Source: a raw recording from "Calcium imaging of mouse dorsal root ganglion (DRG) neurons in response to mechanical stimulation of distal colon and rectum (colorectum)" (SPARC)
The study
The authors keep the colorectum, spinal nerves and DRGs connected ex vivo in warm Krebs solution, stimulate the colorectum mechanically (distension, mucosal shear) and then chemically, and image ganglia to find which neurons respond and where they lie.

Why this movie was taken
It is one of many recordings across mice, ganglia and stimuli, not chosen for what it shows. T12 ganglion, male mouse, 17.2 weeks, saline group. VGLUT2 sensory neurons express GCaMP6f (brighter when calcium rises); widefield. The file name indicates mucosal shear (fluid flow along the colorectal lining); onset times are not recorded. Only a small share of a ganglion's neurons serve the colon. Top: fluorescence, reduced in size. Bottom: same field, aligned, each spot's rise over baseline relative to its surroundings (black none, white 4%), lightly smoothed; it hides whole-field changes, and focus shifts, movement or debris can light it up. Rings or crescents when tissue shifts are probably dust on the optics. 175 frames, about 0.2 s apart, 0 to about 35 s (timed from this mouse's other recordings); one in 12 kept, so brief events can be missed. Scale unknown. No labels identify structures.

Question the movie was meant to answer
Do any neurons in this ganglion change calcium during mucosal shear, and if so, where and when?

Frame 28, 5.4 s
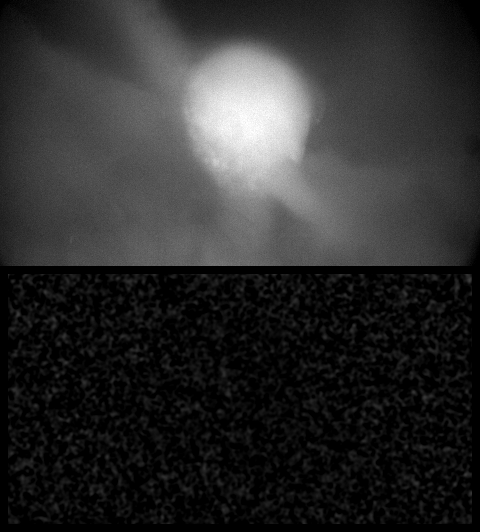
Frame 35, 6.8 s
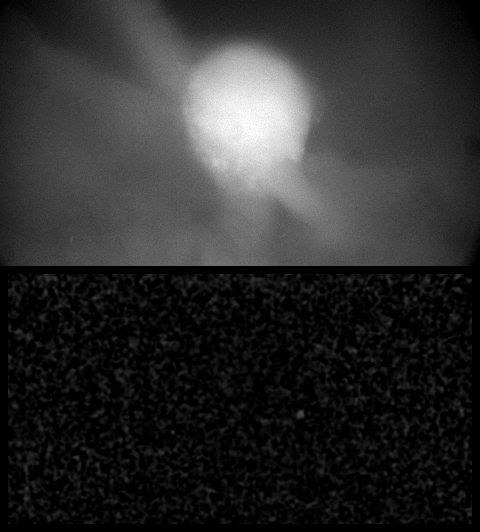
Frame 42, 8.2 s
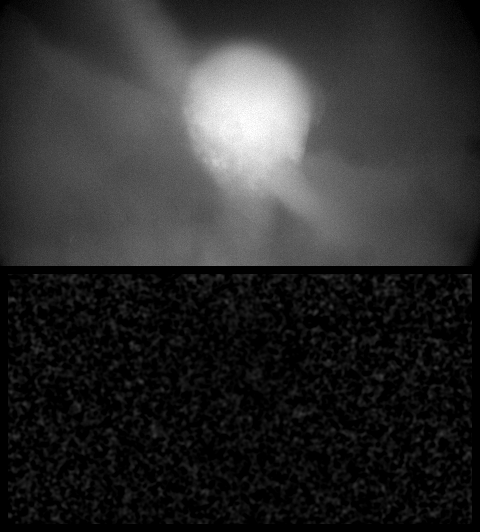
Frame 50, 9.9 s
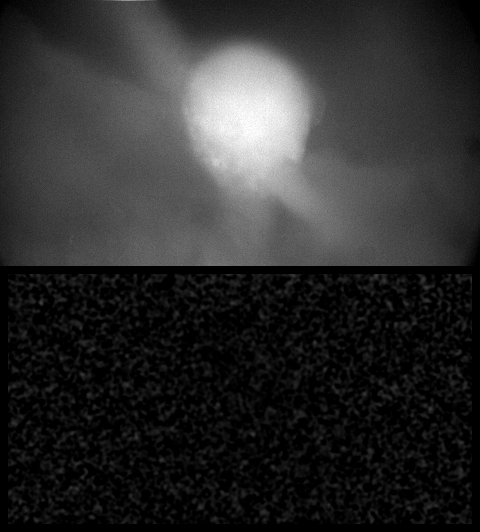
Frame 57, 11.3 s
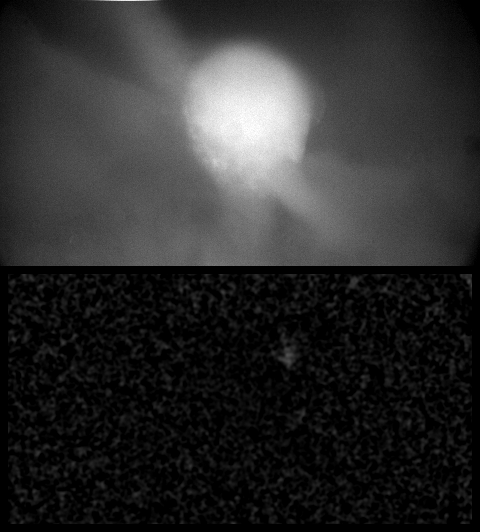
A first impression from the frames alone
One compact, cell-sized spot rises twice about 2 s apart and holds a plateau between. Seen: the spot is sharp at 6.8 s, weaker at 7.8 s, diffuse at 8.2 s and compact again in the same place at 8.9 s; the notes put the peaks at 7.0 and 9.1 s and the return to baseline near 12.5 s. Known: GCaMP6f with slower somatic calcium clearance turns spike bursts into summed, plateau-like rises. Inference: one soma fired two bursts. This is the most soma-like signal in the movie. The notes report that the same site also brightens in a recording labelled as probable distension, so a mixed shear- and distension-sensitive (muscular-mucosal) afferent is possible, but so is a spontaneously bursting cell.

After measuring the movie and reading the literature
Edge neuron flickers, but not clearly to shear
A nerve-cell-sized spot at the edge of a mouse sensory ganglion really does brighten with several humps for about six seconds, but in the one other recording where it was seen it also brightened before any visible sign of the stimulus, so it cannot be called a sensor of fluid flow in the bowel.

What was not tested comes first. No recording without a stimulus, no stimulus times and no nerve block were available, so the cause of this activity remains inference from one cell.

The observation holds. One small spot on the rim of this T12 ganglion, beside the exit of the lower strand, brightens from about 6.0 to 12.5 s. It is present in single raw frames, so processing did not create it. It is compact, stays within about one pixel and reaches 3-4 % at its centre. It lies on a steep intensity border, where motion artefacts are expected. But neighbouring border points stay nearly flat, the ganglion moves by about 0.1 px or less, the spot survives regression on local gradients and blur, and it exceeds all 244 random discs. It is best read as calcium in one sensory cell body.

The rise has more than one hump: a single-peaked shape does not fit. 'Exactly two' is not established. There is a further maximum at 7.8 s, and with a wider disc the second hump is not significant. In this preparation single spikes give transients of over 3 % lasting 1-2 s that sum above 0.5 Hz, so a few spikes would give the same plateau as two bursts.

The link to shear is weak. In the one other movie at this focus (probable distension), the same site brightens from 4.2-4.8 s. The first ganglion displacement there comes at about 8.3 s, followed by steps matching the published four 5-second pressures. So 1 of 2 episodes precedes any visible sign of the stimulus, and the spot is silent during the last two steps, unlike a muscular-mucosal afferent. Displacement is an imperfect clock: a second cell rises about 0.6 s before it, an error much smaller than the spot's lead.

Against my reading: both episodes start within 6 s of recording start and look alike, so something locked to the start of recording, such as the light or a valve, is not excluded. A tiny shift at 4.5 s in the main movie may mark flow onset, and the second distension step coincides with a weak rise. The spot was not seen in the two movies at the other focus, where it is probably out of plane.

I favour ongoing, stimulus-independent or contraction-driven firing (0.55) over a shear response (0.25), a start-locked response (0.12) and artefact (0.05). The nearest paper, PMC7991386, describes evoked responses and never uses the words spontaneous or ongoing. Ongoing discharge in colon splanchnic nerves and spontaneous calcium transients in DRG are known. This is an ordinary case, and a caution for classifying cells without a pre-stimulus control.

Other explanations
1. Shear-evoked, quickly adapting afferent (0.25). For: possible flow-onset shift at about 4.5 s and another near 27 s; the Lyr2 shear movie has shifts at 7.2 and 29.1 s, a similar interval of about 22 s (inference). Against: the same site is active before the first displacement in Lyr1_2. A mixed muscular-mucosal afferent should respond to all four pressure steps; the spot is silent in the last two, so that version is unlikely (about 0.03).
2. Response locked to the start of recording, such as light onset or valve or fluid priming (0.12). For: onsets at 6.0 and 4.2-4.8 s in 2 of 2 episodes. Against: exact times differ by over 1 s; the neighbouring patch at 287,90 and most Lyr2 cells start later. Cells already bright at 0 s occur in several movies (226,176; other-mouse 221,170 and 229,123), consistent with either this or ongoing activity.
3. Motion or focus artefact at a steep border (0.05). For: position. Against: flat neighbours, regression, random-disc null, no shift.
4. Two bursts against several single spikes: not separable. Single-spike transients are over 3-3.5 %, last 1-2 s, and shear spikes are usually below 2 Hz; a few spikes fit as well as two bursts.
5. Two overlapping cells (0.1): centres about 1 px apart, unresolved.
6. Colon contraction driving a real colon afferent: a sub-case of ongoing activity, not testable here.

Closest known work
Nearest opened: PMC7991386 (opened) - same lab, preparation and indicator; shear-evoked spikes usually <2 Hz and resolvable; electrically evoked baseline build-up above 0.5 Hz. Differs: evoked activity only. Left as new: only this one unreported cell with activity before the apparent stimulus in one recording, which is not a new kind of event.
PMC6513768 (opened in part): single spikes >3 %, decay 1-2 s, summation above 0.5 Hz, classes by shear and distension, lumbosacral ganglia only. Explains a humped plateau; no stimulus-free firing in passages read.
PMC11017743 (opened, passages): spontaneous calcium transients in L4 DRG in vivo with GCaMP6s in inflammatory pain. Same kind of signal; differs in indicator, in vivo, inflamed somatic ganglion.
PMC10894664 (opened, passages) and PMC6971316 (opened, passages): mouse colon splanchnic nerve ex vivo has baseline discharge before stimuli, which is subtracted. Same pathway; nerve bundle recording, no somata.
PMC3791392 (search result only, not opened): stretch-activated spinal afferent endings in colon; different site.

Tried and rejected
Edge-motion artefact (border profile, gradient regression, shift trace): rejected, checks. Random-disc null: spot above all 244, a check. Lyr1 and Lyr2 as simultaneous planes of one trial: rejected, displacement times differ. Spot in Lyr2: maxima 40 and 47 against 37-56 in noise windows; uninformative because focus differs. Other mice: 20200609 T12 shear has cells already active at 0 s; 20200110 S1 shear has one cell bright at 0 s and one with four brief transients near 3, 10, 19 and 24 s in the processed trace, only two of which passed the raw-trace threshold; stimulus times unknown, and a large 16 s patch there looks like debris or movement. Recording-start locking: tested by lag and onset comparison, not excluded.

